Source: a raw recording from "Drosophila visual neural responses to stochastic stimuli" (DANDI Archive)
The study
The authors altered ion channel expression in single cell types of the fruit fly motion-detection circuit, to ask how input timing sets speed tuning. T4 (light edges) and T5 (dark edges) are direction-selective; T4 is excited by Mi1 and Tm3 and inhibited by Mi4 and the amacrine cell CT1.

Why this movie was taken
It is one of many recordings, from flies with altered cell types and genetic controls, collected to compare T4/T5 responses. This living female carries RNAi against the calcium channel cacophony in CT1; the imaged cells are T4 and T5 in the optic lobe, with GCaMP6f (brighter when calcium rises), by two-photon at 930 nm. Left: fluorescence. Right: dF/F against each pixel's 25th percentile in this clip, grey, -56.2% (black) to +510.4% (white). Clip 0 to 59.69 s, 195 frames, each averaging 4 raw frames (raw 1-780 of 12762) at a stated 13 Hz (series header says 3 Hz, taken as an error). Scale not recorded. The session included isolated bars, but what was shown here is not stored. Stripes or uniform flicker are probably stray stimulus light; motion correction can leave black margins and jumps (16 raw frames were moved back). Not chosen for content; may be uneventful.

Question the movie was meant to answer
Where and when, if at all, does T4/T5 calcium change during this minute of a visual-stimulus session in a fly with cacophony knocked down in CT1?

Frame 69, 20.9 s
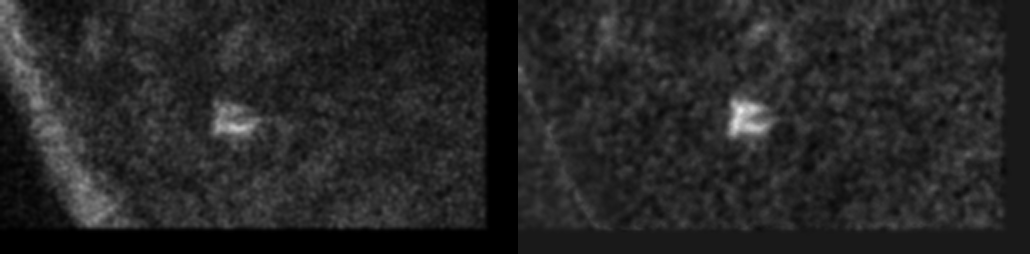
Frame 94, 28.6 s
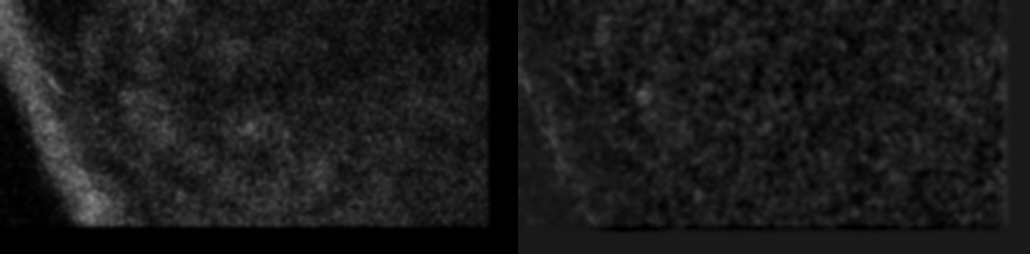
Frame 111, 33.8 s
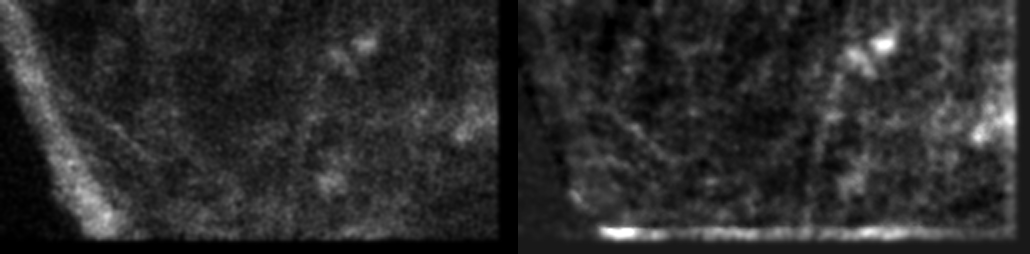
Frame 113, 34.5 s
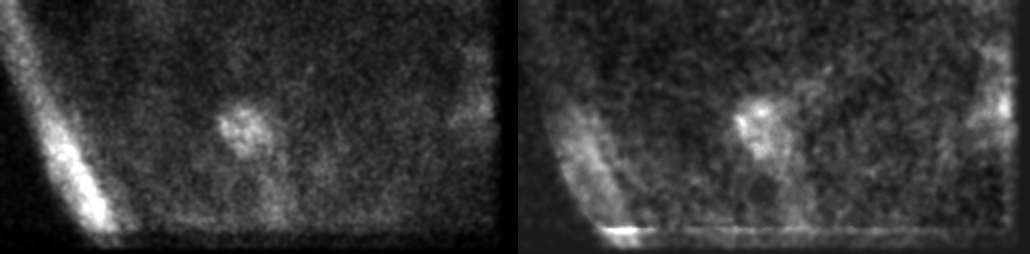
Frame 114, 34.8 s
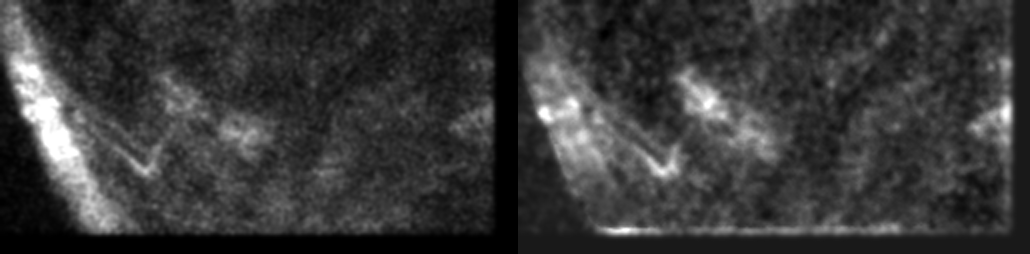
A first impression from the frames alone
Local responses between sweeps line up as slow traverses in the same direction as the fast wave before them. Frames: after the near-to-far wave, activity is faint near the upper band at 16.9-18.5 s, central at 20.3-20.9 s, and far at 22.2 s with one punctum left at 23.7 s. After the far-to-near wave it runs in mirror order: far strand at 36-37 s, its lower limb at 39.1 s, the centre at 40.9 s, and near the band at 42.5-43.7 s. Each takes about 5-8 s, against roughly 2 s for the fast wave. Stray light is steady in both. Inference: a slow feature or bar that barely changes screen light may follow each edge. Alternatively each site has a delayed second response. This would also explain the long far-strand activity without invoking weak CT1 inhibition. The notes treated these events as unrelated.

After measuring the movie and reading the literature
Slow waves between sweeps did not repeat
In one fly, faint spots of activity between fast light sweeps lit up roughly in sweep order, but most spots stayed in place and none of four other flies that could be tested showed the same order, so a slow wave is not supported.

The decisive test, matching these events to the stimulus log and later repeats, cannot be run here; and the test across flies that could be run came out against a slow traverse.

T4 and T5 map the visual field across the optic lobe, so an edge crossing the screen should draw a calcium wave. The clip shows four fast waves, near about 12, 24.5, 34.5 and 46.5 s. The first reader saw fainter events between them as two slow waves in the same directions.

The events are real: the centre patch at 19.1-22.5 s reaches z 37 and the far strand at 35.1-39.7 s z 36. Their order in this fly is also partly supported. When I replaced image position by each block's own fast-wave arrival time, slow peaks followed it in both phases (rho 0.40, 45 blocks; 0.32, 36 blocks), and more clearly in the steady part of the second (0.74, 16 blocks). But the steady part of the first reversed (-0.36, 31 blocks), neighbouring blocks are not independent, and the timing was stretched only 1.3-1.5 times, not 3-4 times. Other order tests disagreed: position-time correlation supported the second phase only, and a straight-line search neither.

Two observations weaken the idea of one travelling feature. Four of five patches or parts measured barely move, while the whole far strand shifts as one part replaces another. And light was changing at the end of the first sequence and start of the second: ramps fit 20.9-26.3 and 31.9-38.1 s.

A slow bar shown to every fly should repeat. None of five other movies shows it in both phases. Of four with enough blocks, none has significant same-order timing in a full bright phase, and two are reversed in the second. Some of these tests have few blocks, so a weak effect could be missed.

I favour separate local events, some linked to the neighbouring sweeps, with a partly accidental order (about 70%). A delayed second response is the best rival (about 12%): first-phase lags are about 8 s at three sites, but second-phase lags vary. Cause is untested: luminance drive, spontaneous activity, and retinal movement, known to excite tangential cells (PMC10103069), all remain open. Activity is not generally higher in bright light: both pairs favour bright in 4 of 6 movies, one pair barely. Long fixed patches occur in one of three controls, so nothing here can be credited to CT1.

The nearest paper I opened, PMC13211874, records T4/T5 with similar edges; passages read describe no such traverse. The source paper was not available. What remains is an unrepeated order in one fly.

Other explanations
Delayed second response at each site (about 12%). For: in A the lags from fast to slow peak are about 8 s at near, centre and far sites, and block slopes of 1.3-1.5 are near the 1 expected. Against: in B lags grow from about 1-3 s (far) to about 7 s (near); not seen in 4 testable flies.

Slow faint feature following each edge (about 6%). Predicts the same order in every fly; 0 of 4 testable show it. Against my reading: other6 has its best straight lines at +14 px/s in both phases (scores 0.80 and 0.74, above the main movie's; p 0.07 and 0.20), but with no reversal between phases. Activity at 16.5-21.5 s correlates with the main movie at -0.41, -0.29, 0.41, -0.10, -0.20; over both phases together it is 0.68 in other2 and 0.45 in other6, partly from shared decay.

Retinal movements over a stationary image (about 8%). PMC10103069 supports the mechanism in tangential cells; no eye tracking here.

Motion, registration or display artefact (about 4%).

Weak CT1 inhibition: cannot be claimed. Long fixed patches occur in 1 of 3 controls in both phases (other6), and brief ones in other4.

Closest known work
PMC13211874 (opened by passages) is nearest: GCaMP6f in T4/T5 with ON/OFF edges at 20 deg/s; control T4/T5 hardly respond to full-field flashes, while Mi1 has a sustained plateau. Differs: manipulates C2/C3; the passages read describe no slow traverse. What is left as new: only an unrepeated order of local events in one fly.
PMC10103069 (opened by passages): spontaneous retinal saccades excite tangential cells in a stationary scene. Differs: no T4/T5 imaging in passages read.
PMC8371135 (opened, one passage): sustained Tm9 responses to full-field OFF flashes. Differs: an input cell.
PMC5047565 (abstract only): lobula plate topography of T4/T5 terminals for diagonal motion. Differs: response during motion.
PMC5582866, PMC6917495 (abstracts only): T4/T5 direction mechanisms.

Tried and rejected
Straight-line search: fails its own positive control in other3 (known sweeps p 0.10-0.39) and partly in others, so its nulls are weak; p 0.04 in other2 phase B and other3 phase A, at about 59 px/s. Position-time test in other phases: other3 A r -0.35 p 0.042, other6 A -0.20 p 0.018 and other5 A -0.95 p<0.002, all opposite to their preceding sweep; other5 B +0.50 p 0.024, also opposite. That test also missed the main ON2 sweep (r -0.08), so it is imperfect.
Site-timing positive control (agreement of two fast sweeps): rho 0.49-0.93 except other3 and other5 first pair (0.02, 0.04).
Bright-over-dark contrast: my earlier measure used the dark phases as baseline. With an unbiased baseline, bright exceeds the following dark phase in both pairs in 4 of 6 movies (one pair a virtual tie, other3), not in other4 A or other5 B. So a general bright-phase effect is not shown.
Could processing make it? Averaging four raw frames blurs by about 0.3 s and cannot create seconds of delay. A single optical plane can make one extended response look like separate patches. Display dF/F was not used for timing. Frame-median subtraction gives negative values during sweeps and black right blocks at 11.7-12.6 and 24-25 s hide far sites, so fast arrival there is uncertain. A one-minute excerpt allows a chance order.

